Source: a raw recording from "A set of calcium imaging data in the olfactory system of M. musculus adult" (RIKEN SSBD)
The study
In vivo two-photon GCaMP imaging of sensory neuron cell bodies, their axon terminals in olfactory bulb glomeruli, and mitral/tufted cells. The collection compares activity during nasal airflow (natural breathing, artificial sniffing or continuous flow) and during odors at several dilutions.

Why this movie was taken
It is one of many trials in an amyl acetate/valeraldehyde mixture series, given with periodic or continuous airflow. Here the mixture is 'AAval' 1:100000 (proportions unknown) with continuous airflow, both inferred from labels; the odor itself may be pulsed. The structures are inferred to be mitral/tufted dendrites in glomeruli; GCaMP variant not recorded. Both panels show the same 509 x 24 µm strip, 0.66 µm per pixel. Top: gray fluorescence. Bottom: dF/F against the 41-46 s mean, blurred 4 µm: black no change, red +30%, yellow +80%, white +150% or more, blue -25%, cyan -50%. It has 188 frames 0.106 s apart, each the mean of 3 scans, covering 41.0-60.8 s of a 315 s recording. Stimulus times are not recorded; first odor onset, about 48 s, is inferred from sampled trials of the series. No motion or bleaching correction, so movement or drift can mimic signal. The trial was not chosen for its content and may be uneventful.

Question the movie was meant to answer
Does fluorescence in this strip change around the first odor presentation under continuous airflow and, if so, where and when?

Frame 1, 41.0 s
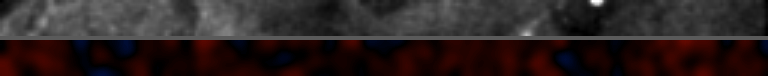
The strip crosses the glomerular layer of the mouse olfactory bulb, where the GCaMP signal probably comes from mitral and tufted cell dendrites. In general, the axons of sensory neurons expressing one receptor type converge on a glomerulus and release glutamate onto these dendrites, while periglomerular and short-axon cells limit both that release and the dendrites' response. Depolarization admits calcium through NMDA receptors and voltage-gated channels, and GCaMP brightens, lagging the spikes and decaying more slowly. Sensory neurons also respond to airflow pressure, so steady flow can itself set a background drive, without the inhale-exhale rhythm that normally packages input. The trial asks whether a dilute amyl acetate/valeraldehyde mixture adds a response above that background.

The dendrites are now in the pre-odor period, with resting calcium. Their neuropil forms broad, mottled fluorescent territories, probably glomeruli, parted by dim gaps that may be vessels or unlabelled cells; one compact, very bright body beside a dark gap could be a soma or a filled, unhealthy cell. Most of the strip sits slightly above its 41-46 s mean, with small patches just below it, including the one enlarged. Such weak, scattered deviations fit spontaneous activity, detector noise or slight movement, and no glomerulus stands out as active.

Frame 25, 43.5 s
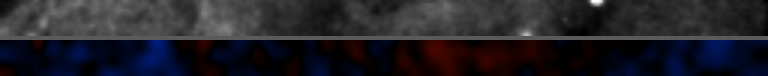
The dendrites remain at rest, with a fluctuating calcium signal but no sustained response. The strongest deviation is a patch roughly 50 µm wide beside the dark gap, plausibly one small glomerulus or part of one. It rises to about 10% above its mean at 42.6-42.7 s, then falls 5-7% below it by 43.0 s.

A brief shared burst of mitral/tufted activity could light up a patch that size, since dendrites in one glomerulus are coupled by gap junctions and glutamate spillover. The thin process above the neighbouring bright spot is clearer at 42.7 s, but it lies inside the patch and would brighten with it, so it is not independent evidence of movement. Sideways shifts stay within about a micrometre; a small depth shift cannot be excluded.

The mild elevation across most of the strip at 41.0 s was gone by 41.4 s, so it was not a lasting airflow drive. Other territories drift weakly without a strip-wide rhythm. In trials of this series with periodic airflow, the same territories swing together about 1.6 times per second before odor, so the lack of that rhythm here fits steady flow.

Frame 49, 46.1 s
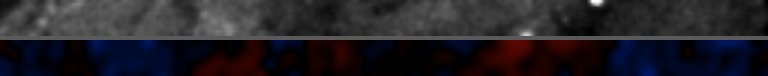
The dendrites are still at their pre-odor baseline, with separate territories brightening briefly at different times. The broad territory before the dark gap is about 3% below its mean at 44.0 s, about 9% above at 44.4 s and slightly below again at 44.8 s. The patch beside the gap, which flickered at 42.7 s, follows only weakly then, but rises to about 9% at 45.9-46.0 s. Across the gap, a territory of roughly 90 µm makes two flickers of 5-6%, at 44.7-44.8 and 45.1-45.2 s, returns to baseline between them and is about 4% low by 46.1 s.

Each flicker is about glomerulus-sized, and opposite halves of a territory rise and fall together while the two ends of the strip do not. That fits spontaneous synchronized activity in one glomerulus's dendrites better than detector noise, which would not respect such borders. The bright bodies hold position, although small shifts in depth remain possible.

Dips below the mean need not be inhibition, since the reference window includes these rises. Nothing persists or recruits the whole strip.

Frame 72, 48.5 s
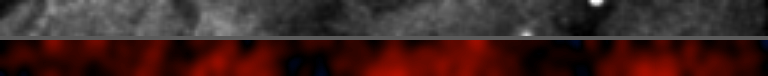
The dendrites now show their first near-simultaneous rise across separate territories, possibly the start of an odor response. Until 48.0 s they keep fluctuating around baseline. The territory beyond the dark gap rises by about 4% at 47.4 s, lapses to about 6% low at 47.9 s, reaches about 7% at 48.1-48.2 s and dips again at 48.4 s. At 48.5 s the narrower and broad territories before the gap both reach about 12%, the one beyond it 10% and the far one 7%, while the dark gap and a dim zone between territories stay near baseline. No earlier moment raised all four this much.

The timing fits the inferred onset near 48 s. If odor has arrived, sensory axons to several glomeruli are probably releasing glutamate together, as expected of a mixture whose components activate overlapping receptor sets. The earlier rise beyond the gap lapsed before the shared one and matches its pre-odor flickers, so it is not evidence of a more sensitive glomerulus.

The bright bodies hold their positions, arguing against lateral shift, though not depth movement. A weaker strip-wide elevation at 41.0 s vanished within 0.4 s, so persistence is the test.

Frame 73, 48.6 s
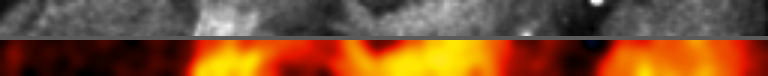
Mitral/tufted dendrites in at least three probable glomeruli now depolarize together, and this looks like the odor response proper. Within about 0.1 s, a roughly 50 µm territory and a broader one of about 110 µm climb from about 12% to 65% above baseline, reaching 80% in their brightest parts, while the territory beyond the dark gap goes from 10% to about 50%. Sensory axons are probably releasing a synchronized volley of glutamate, with dendritic coupling and spillover helping each glomerulus rise as a unit. The dim zone between the two and the patch beside the gap rise less, by about 20-25%, through weaker drive or dendrites and scattered light from their neighbours.

The territory at the far end from the gap stays only about 5% above baseline. Its receptors may be insensitive to this dilute mixture, or inhibition may hold it down; a near-baseline signal cannot separate these.

Sharp territory borders, a nearly unchanged gap and stationary bright bodies make movement an unlikely cause. The territory that flickered first is now the weakest of the three, which fits its early rises being spontaneous.

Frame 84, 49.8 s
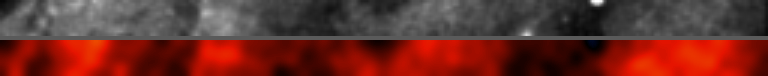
The odor-driven dendrites in the three probable glomeruli stay active for about a second, and their calcium signal peaks twice together. It reaches about 95-110% at 48.8 s, falls to 55-65% at 49.1-49.2 s, returns to 90-100% at 49.4-49.5 s, then drops to 20-30% by 49.8 s. The patch beside the gap follows with two peaks of about 43%.

The same double peak, 0.5-0.6 s apart, occurs in three other trials of this series, under steady or periodic airflow. That repeatability points to a stimulus-locked cause, probably pulsed odor delivery or residual airflow pulses, with network inhibition perhaps deepening the trough. It makes chance depth movement an unlikely explanation, and tissue texture in the responding territories changes little between peaks and trough.

The far territory now responds weakly and late: it climbs to about 23% at 49.1 s, falls to 6% at 49.4-49.5 s and returns to 21% at 49.8 s. Its crests match its neighbors' trough and decline, so release from lateral inhibition is possible. In the other steady-flow trial it also rises late, to about 15%, but without clear opposition, leaving simply a weaker, slower response equally likely.

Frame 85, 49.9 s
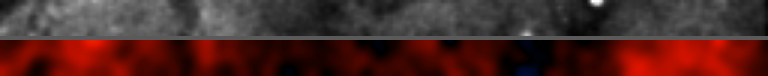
The mitral/tufted dendrites lose most of the remaining odor-evoked calcium signal, but not equally. Within about 0.1 s, the broad territory before the dark gap falls from about 20% to 8% above baseline, its narrower neighbor from about 24% to 10%, and the patch beside the gap to baseline. The dendrites beyond the gap keep more of their elevation, going from about 30% to 22%. The same territory also outlasts the others in the other trials of this series, so its slower decline is a property of that glomerulus: its sensory axons may fire longer, inhibition may be weaker there, or its dendrites may clear calcium more slowly.

The far territory eases from about 21% to 16%, a step close to its frame-to-frame flicker, so it neither clearly joins the decline nor opposes it.

The fall continues smoothly from 49.5 s and looks like the end of input followed by calcium clearance. The slight dip below baseline near the small bright spot is no larger than pre-odor flicker, so it is not evidence of suppression. After the earlier rebound, this could still be another trough rather than the end of the response.

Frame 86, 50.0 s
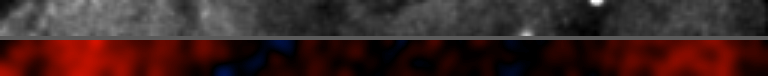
The mitral/tufted dendrites in all three responding glomeruli are now at or approaching their pre-odor calcium level. The narrower and broad territories are within 2-3% of baseline. Beyond the dark gap, neuropil falls from about 22% to 12%, lowest nearest the gap and still around 17% in its brightest parts, so this glomerulus trails the others by about 0.1-0.2 s. Longer sensory input, weaker inhibition or slower calcium clearance could each account for so short a lag.

A faint dip along the narrower territory's border matches pre-odor flicker and does not establish inhibition.

The far territory does not follow them: its dendrites hold about 17% above baseline, up to 24% in patches. It has stayed above baseline at every moment since 48.5 s, which no pre-odor flicker did, so it probably has a weak, late odor response of its own. Relief from lateral inhibition as its neighbors quiet could add to this, and a small depth shift is not excluded. Renewed bursts would show this to be another trough.

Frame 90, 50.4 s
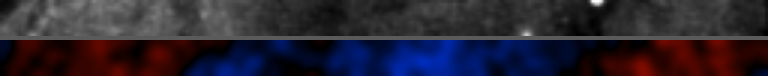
The mitral/tufted dendrites of the broad glomerulus before the dark gap now fall below their pre-odor calcium level, an undershoot that may mark post-excitatory suppression. Their signal slides steadily from about 2% low at 50.1 s to 11% low by 50.4 s, about 16% in the deepest parts. The narrower territory follows to about 6% low.

Less glutamate from the sensory axons, whether through adaptation, airflow change or periglomerular inhibition of their terminals, could lower tonic drive; direct inhibition of the dendrites and spike-activated potassium currents could also contribute. When glutamate and calcium were imaged together in mitral/tufted dendrites, suppressed calcium nearly always came with reduced glutamate [PMC8059884], which favors weaker input.

The progressive fall, confined to territories that had just responded, is unlike the earlier brief flickers, and the bright bodies hold position, though depth movement remains possible. Dendrites beyond the gap instead dim to about 3-5% above baseline and recover to about 8%, so suppression is not uniform. The far territory drops to about 6% as its neighbors quiet, which weakens the disinhibition idea.

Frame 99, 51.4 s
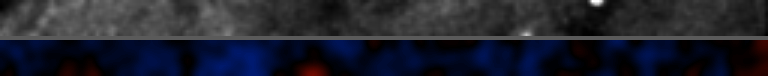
The mitral/tufted dendrites stay quiet after their burst, and the undershoot in the broad glomerulus slowly lifts. Its neuropil is about 11% below the pre-odor mean at 50.5 s, near 8% at 51.0 s and about 3% at 51.4 s, while the narrower territory stays about 8% low. Waning periglomerular inhibition, returning tonic glutamate release or closing of spike-activated potassium channels could produce such a recovery over about a second. No strong burst returns, so the excitatory response has probably ended rather than paused.

The far territory loses its elevation by 50.7 s and is at most about 4% low at 51.0 s, within its pre-odor flicker. The deficit is therefore still clearest in the two strong responders before the gap, which argues against dimming of the whole strip by bleaching or falling laser power. Beyond the gap, dendrites dip about 5%, rise about 4% at 51.1 s and relapse, which matches pre-odor flicker, as does a small bright patch in the dim zone at 51.4 s.

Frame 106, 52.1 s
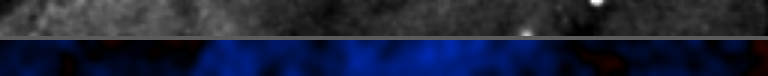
The mitral/tufted dendrites of the broad glomerulus sink below their pre-odor calcium level a second time, so the recovery at 51.4 s was only partial and temporary. Their neuropil is about 4-6% low at 51.5-51.7 s, then reaches 11-12% low by 51.9 s and stays there through 52.1 s. The narrower responding territory goes from about 5% to 10% low.

Renewed periglomerular inhibition or weaker tonic sensory input could explain this. A spike-activated potassium current left over from the burst fits less well, because it should decay rather than return without visible new activity.

The third responder, beyond the gap, does not share the sustained dip: it rises by about 3% at 51.8 s and is about 3% low at 52.1 s, both within flicker. The far territory brightens to about 9% at 51.6 s and fades within 0.3 s, a little larger than its pre-odor flickers. This unevenness argues against uniform bleaching, and the bright bodies stay put, although a local depth shift could still lower the middle of the strip.

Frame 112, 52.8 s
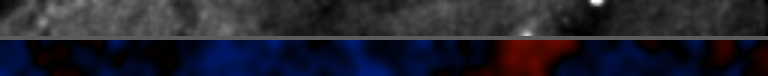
The mitral/tufted dendrites of the broad glomerulus climb out of their second dip, while a patch of neuropil beside the dark gap brightens by itself. The broad territory is deepest, about 13% low, at 52.4 s, then eases to 9% by 52.6 s and 4% by 52.8 s; the narrower territory stays about 8-10% low. Two dips and recoveries without a new strong burst suggest fluctuating inhibition or tonic sensory drive, and fit poorly with bleaching, which does not reverse.

The patch, about 50 µm wide, jumps from about 3% below baseline to 9% above within about 0.1 s. The same neuropil flickered alone before odor and was only partly driven by it, so it is probably a small glomerulus, or a dendritic tuft subgroup, active spontaneously. The process above the bright spot is clearer again, but it lies within this patch and should brighten with it; a depth shift remains possible without being required. The far territory's rise of about 4% at 52.3-52.4 s is within its earlier flicker.

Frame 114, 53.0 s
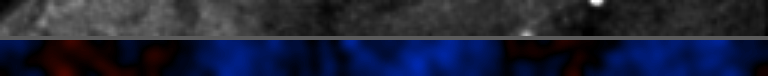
The mitral/tufted dendrites in all three responding glomeruli now sit below their pre-odor calcium level together. The broad glomerulus's recovery at 52.8 s was only momentary, as its neuropil falls to about 7% low at 52.9 s and 10% by 53.0 s. The narrower territory goes from about 6% to 10% low. Dendrites beyond the dark gap, which escaped the earlier long dip, slide from about 2% to 10% low, so the unevenness at 52.1 s is now less marked. A shared loss of tonic sensory drive, or inhibition linking these glomeruli, could produce this.

The patch beside the gap holds about 7% at 52.9 s and is back at baseline by 53.0 s, as its pre-odor flickers were, so it was no sustained response. The far territory stays within about 3% of baseline. It therefore shows no opposite swing large enough to need disinhibition or a tilt of the strip, and its position at baseline again separates the responders' dip from general dimming.

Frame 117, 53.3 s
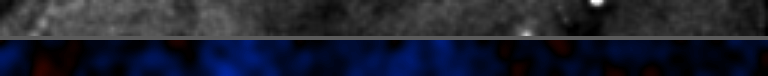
The mitral/tufted dendrites of the three responding glomeruli separate again as their shared low-calcium state lifts unevenly. Beyond the dark gap, neuropil is still about 9% low at 53.1 s, then recovers to 5% low at 53.2 s and 2% by 53.3 s. The broad glomerulus eases from about 11% to 6% low, while the narrower territory, deepest at about 13% low at 53.1 s, remains about 9% low. The joint dip at 53.0 s was therefore too brief to show that inhibition or lost tonic drive links all three. Persistent suppression now has its best support in the narrower territory, although local depth drift could also keep it low.

The far territory's dendrites make no clear response: they stay within about 2% of baseline throughout, with only small patches up to about 7% at 53.1 s. They do not mirror the recovery beyond the gap, which gives no support to a tilt of the strip or to reciprocal inhibition between the two ends.

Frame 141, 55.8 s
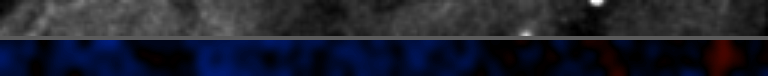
The mitral/tufted dendrites of the narrower and broad glomeruli stay below their pre-odor calcium level throughout, on average about 8% and 7% low, so a lasting reduction now has support in both. Prolonged inhibition or reduced tonic sensory input could hold them down. Similar deficits follow the burst in these two territories in other trials of this series, which makes a chance drift in depth less likely, and bleaching should also have lowered the far territory.

The far territory's dendrites flicker rather than respond steadily. Their neuropil rises to about 11% at 54.2 s, decays to within a few percent of baseline from 54.5 to 55.3 s, rises again to about 10% at 55.4-55.5 s and is about 4% low by 55.8 s. These two short events resemble the flicker at 51.6 s, so spontaneous synchronized bursts in one glomerulus are plausible. Dendrites beyond the dark gap are about 10% low at the second event but only 5% low at the first, too inconsistent to show reciprocal inhibition or tilt. The patch beside the gap brightens by 5-8% at 53.7-53.9 s and fades, as before.

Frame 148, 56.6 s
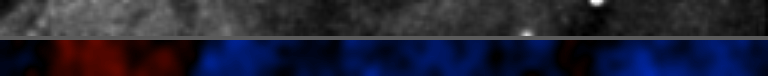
The far territory's mitral/tufted dendrites recover from their dip and brighten again, while neighbouring responders sink. Their neuropil passes through baseline around 56.2-56.3 s, reaches about 3% at 56.4 s and holds near 7% at 56.5-56.6 s. Another small rise so soon after those at 54.2 and 55.4 s looks like continued spontaneous flicker rather than a delayed odor response.

The adjoining narrower glomerulus deepens from about 5% low at 56.0 s to 12% low at 56.5 s, beginning before the far rise is clear. Less lateral inhibition from quieter neighbours could therefore release the far dendrites. The abrupt border between them fits separate glomeruli better than a smooth tilt, although one coincidence is weak evidence for coupling.

Dendrites beyond the dark gap lose a small bright patch and reach about 9% low by 56.6 s. The broad glomerulus instead dips most, about 8% low, at 55.9-56.1 s, before the far rise, then partly recovers. The patch beside the gap only flickers.

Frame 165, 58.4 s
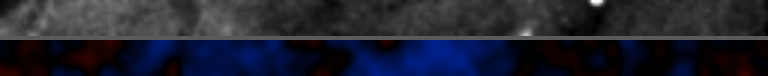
The far territory's mitral/tufted dendrites show brief swings rather than a sustained response, while the narrower and broad glomeruli stay below their pre-odor calcium level. The far neuropil drops from about 7% above baseline to 5% below by 56.9 s, recovers to 4% by 57.5 s, dips to 6% low at 57.7 s, holds about 8% at 58.1-58.2 s and is back at baseline by 58.3 s.

Opposite halves of the territory move together, so this is probably synchronized activity in one glomerulus, superimposed on noise of a few percent. Some falls take only 0.1-0.3 s, which is quick for GCaMP decay, so a small depth movement may contribute. The process above the small bright spot offers no support for that, since its clarity does not follow the far signal.

Dendrites beyond the dark gap dip with the far territory at 57.7 s and recover with it by 58.1 s, which counts against both a fixed tilt and reciprocal inhibition. The middle glomeruli stay mostly 5-11% low, compatible with prolonged inhibition or lower tonic sensory input, apart from a brief recovery of the narrower one to about 3% low at 58.3 s.

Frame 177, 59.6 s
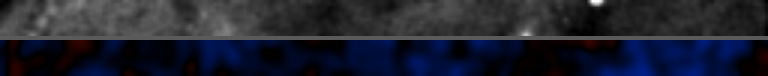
The far territory's mitral/tufted dendrites brighten once more, while the three odor responders produce no second burst. The far neuropil climbs over about 0.3 s to 8-11% above baseline at 58.7-58.9 s, is still near 9% at 59.0 s, and is within 2% of baseline from 59.1 s. Lasting about 0.4 s and filling the territory, this fits another spontaneous burst in one glomerulus, though the quick fall leaves a little depth movement possible.

The narrower glomerulus now changes state: after sinking about 9% low at 58.9 s, it returns to its pre-odor level at 59.2-59.5 s, the longest recovery since its undershoot began, then slips to 5% low by 59.6 s. The broad glomerulus stays about 5-6% low meanwhile. Whatever holds the narrower dendrites down is therefore reversible and can lift in one glomerulus alone, as varying tonic input or inhibition would, and as bleaching would not.

Dendrites beyond the dark gap are about 8% low as the far territory peaks, near baseline at 59.1 s, then about 7% low by 59.6 s without a far rise, so they are not consistently tied to it. The patch beside the gap only flickers.

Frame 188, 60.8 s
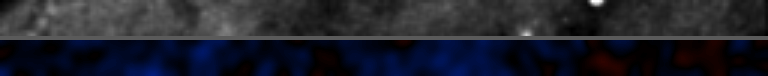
The mitral/tufted dendrites end the movie without a second odor burst, and the middle glomeruli dip once more. The narrower one, about 6-8% low from 59.8 s, reaches 12% low at 60.5 s, and the broad one is about 9% low at 60.3-60.5 s; both ease to about 3-5% low by the end. The far neuropil rises by only about 5% at 60.4 s and is 3% low at 60.8 s, within its pre-odor flicker, so this is no convincing opposite swing. Since the burst, the far and responding territories have varied almost independently, which gives little support to steady reciprocal inhibition or to tilt.

Dendrites beyond the dark gap recover from about 7% low to their pre-odor level, so their late deficit was not permanent bleaching.

Overall, the convincing odor-timed event is the double-peaked burst in three probable glomeruli from about 48.5 to 50 s, with weaker signals in the patch beside the gap and, late, in the far territory. The deficit that follows in the middle strip is best explained by suppression or reduced tonic drive, since it also follows the burst in other trials; the far territory's later flickers show no clear link to odor.

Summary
Sensory axons expressing one receptor type converge on a glomerulus and release glutamate onto mitral/tufted dendrites, which probably carry this GCaMP signal; periglomerular and short-axon cells restrain both. From 41 to about 48 s the dendrites stayed near rest, with weak local flickers of up to about 10%. By 48.5 s most of the strip rose by 7-12%. At 48.6 s three probable glomeruli climbed sharply together, peaking at about 95-110% at 48.8 s, dimming to 55-65% at 49.1-49.2 s, rebounding to 90-100% at 49.4-49.5 s and falling to 20-30% by 49.8 s. The patch beside the dark gap followed at about 43%. The narrower and broad glomeruli were at baseline by 50.0 s, the one beyond the gap slightly later, so the burst was transient and modulated in common.

The narrower and broad glomeruli then sank below their pre-odor level from about 50.1-50.4 s and, apart from brief recoveries, mostly stayed 4-13% low to the end at 60.8 s. Dendrites beyond the dark gap dipped and recovered repeatedly. The far territory rose weakly and late, to about 20% at 49.1 and 49.8 s, then flickered by about 10%. No second burst followed. These percentages include detector offset, so true fractional changes are larger.

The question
Yes: fluorescence rises around the inferred onset, at about 48.5-50 s, in the narrower and broad glomeruli before the dark gap and the territory beyond it. The frames at 48.6-49.4 s show this best; the 41.0 s baseline and the fading 49.8 s frame bracket it. The size, sharp borders, synchrony and recurrence of the same pattern in three other trials of the series make movement a very unlikely cause.

The answer is partial. The change is clear and repeatable, but stimulus times are unrecorded and no odor-free trial was available, so odor as its cause remains an inference. The later deficit (52.1, 55.8 and 60.5 s) recurs after the burst in the other trials, which favors suppression or lower tonic drive over drift.

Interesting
1. The burst had two peaks 0.5-0.6 s apart despite continuous airflow, and so did the other steady-flow trial and two periodic-flow trials. Confidence in the double peak is high; its cause is open. Pulsed odor delivery, residual airflow pulses or rhythmic inhibition could pace the dendrites. Before odor the periodic trials oscillated about 1.6 times per second in every territory and this one did not, so airflow alone is unlikely to set the pace here. Recording odor concentration, nasal pressure and respiration would separate these.

2. Two strong responders stayed mostly low for about ten seconds. Less sensory glutamate or lasting inhibition could do this; elsewhere, suppressed mitral/tufted calcium nearly always accompanied reduced glutamate [PMC8059884]. The deficit is fairly clear and repeats across trials; its cause is uncertain. Odor-free trials would test for slow decline; imaging glutamate or axon terminals while blocking GABA-B receptors would test presynaptic inhibition.

3. The far territory answered weakly and late, with crests during its neighbors' trough and decline, then flickered as a unit. It may be a weakly tuned glomerulus under lateral inhibition. Confidence is low: the other steady-flow trial showed the late rise without clear opposition, and after the burst the far signal varied almost independently of its neighbors. Volumetric imaging, single-component odors and silencing short-axon cells could distinguish tuning, inhibition and small depth shifts.

